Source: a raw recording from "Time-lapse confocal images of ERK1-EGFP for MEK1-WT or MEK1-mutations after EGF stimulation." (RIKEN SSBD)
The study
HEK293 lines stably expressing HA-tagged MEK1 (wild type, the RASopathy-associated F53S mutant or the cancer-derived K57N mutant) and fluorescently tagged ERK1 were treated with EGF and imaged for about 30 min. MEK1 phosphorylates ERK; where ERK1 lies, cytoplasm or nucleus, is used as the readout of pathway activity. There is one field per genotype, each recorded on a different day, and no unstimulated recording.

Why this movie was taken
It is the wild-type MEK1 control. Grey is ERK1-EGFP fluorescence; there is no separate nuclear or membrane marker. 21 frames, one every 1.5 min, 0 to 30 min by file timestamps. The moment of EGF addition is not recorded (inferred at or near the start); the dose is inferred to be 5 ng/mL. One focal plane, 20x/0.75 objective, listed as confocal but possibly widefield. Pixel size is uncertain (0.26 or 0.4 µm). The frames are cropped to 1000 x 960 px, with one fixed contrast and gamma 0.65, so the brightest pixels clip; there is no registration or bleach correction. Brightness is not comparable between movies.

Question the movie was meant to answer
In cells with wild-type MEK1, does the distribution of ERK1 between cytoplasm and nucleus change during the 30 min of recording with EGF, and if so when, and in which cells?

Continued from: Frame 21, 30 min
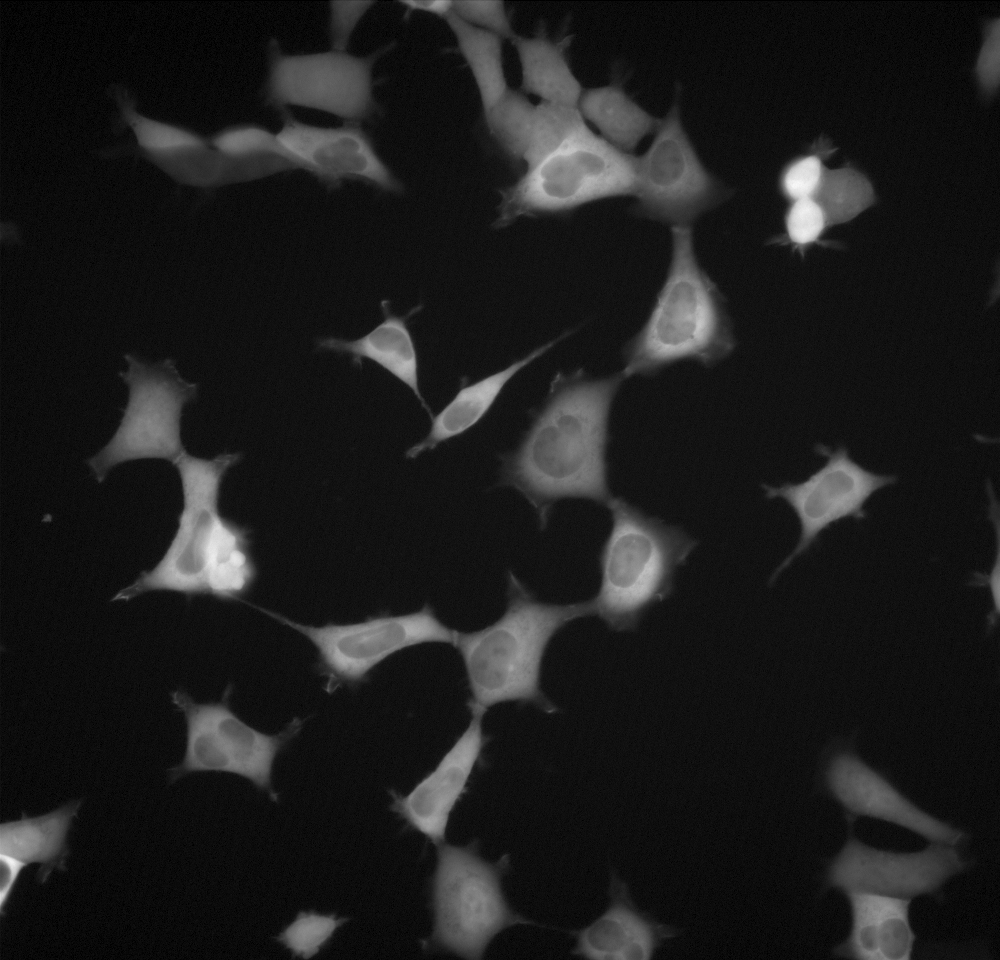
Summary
EGF receptors signal through Ras, Raf and MEK1 to ERK. In other work, MEK1 holds resting ERK in the cytoplasm, and phosphorylation releases ERK to enter the nucleus. At 0 min, about half of the cells partly excluded ERK1-EGFP from their nuclei; others held it evenly or, as in the triangular cell, somewhat more in the nucleus. By about 4 min edges ruffled more and ERK1 began to enter. Nuclear ERK1 peaked at 6 to 7.5 min: excluded nuclei nearly matched the cytoplasm, with dark patches that are probably nucleoli, while several cells that began even or nuclear became plainly brighter in the nucleus. Many cells contracted between 6 and 9 min. ERK1 returned by about 9 min in some cells and by 12 to 14 min in others, and changed little after 18 min. Feedback, phosphatases, renewed MEK1 binding or release from nuclear anchors could drive this, but location alone cannot show them. A bright rounded cell at upper right became two spheres by 18 min, which put out spikes by 30 min, probably after division; a second one at left probably divided too.

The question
Yes: in most readable cells ERK1 shifted transiently into the nucleus. In nine cells that began with exclusion, the median nucleus-to-cytoplasm brightness ratio rose from about 0.7 to 1.1 at 6 to 7.5 min and fell to about 0.9 by 14 min. Frames at 0, 7.5 and 14 min show this best in the two joined elongated cells; the 6 min frame shows true nuclear enrichment in the triangular cell, several upper-cluster cells and the dim cell near the upper left. The oval-nucleus cell only weakened its exclusion and did not fully return; the very bright lower-left cell kept strong exclusion while it stayed in view. Focus does not explain the pulse, because dark nuclei lost contrast while bright ones gained it. Cell thickness and out-of-focus light affect the ratios. The two mutant fields also show nuclear entry within the first 10 min, which supports a stimulus-locked response, but without an unstimulated recording EGF cannot be proven as the cause.

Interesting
1. Edge activity and ERK1 rise together but later separate. Protrusion increased at 4 to 6 min with nuclear entry and receded by 9 min as cells contracted; it recurred in some cells at 21 to 22 min without re-entry, suggesting local Rac or PI3K control. Moderately sure of the timing. Test: image Rac and ERK activity reporters together, with PI3K or MEK inhibitors.

2. The very bright lower-left cell kept excluding ERK1, whereas other bright cells, such as the one in the upper cluster, responded, so expression alone does not decide. Its ratio of MEK1 anchor to ERK1 may be high, or its receptor signalling weak. The exclusion is clear but the cause is a guess, from one cell at the field edge. Test: stain HA-MEK1, total ERK and phospho-ERK in the same cells, and vary MEK1 expression.

3. Several cells have paired or deeply lobed nuclei, and the paired nuclei of the two-nucleus cell lost and regained contrast together. Failed cytokinesis could produce them, with both nuclei sharing one cytoplasmic signal. The shapes are clear, their origin uncertain. Test: add DNA and membrane markers, follow divisions for a day, and compare the parental line.

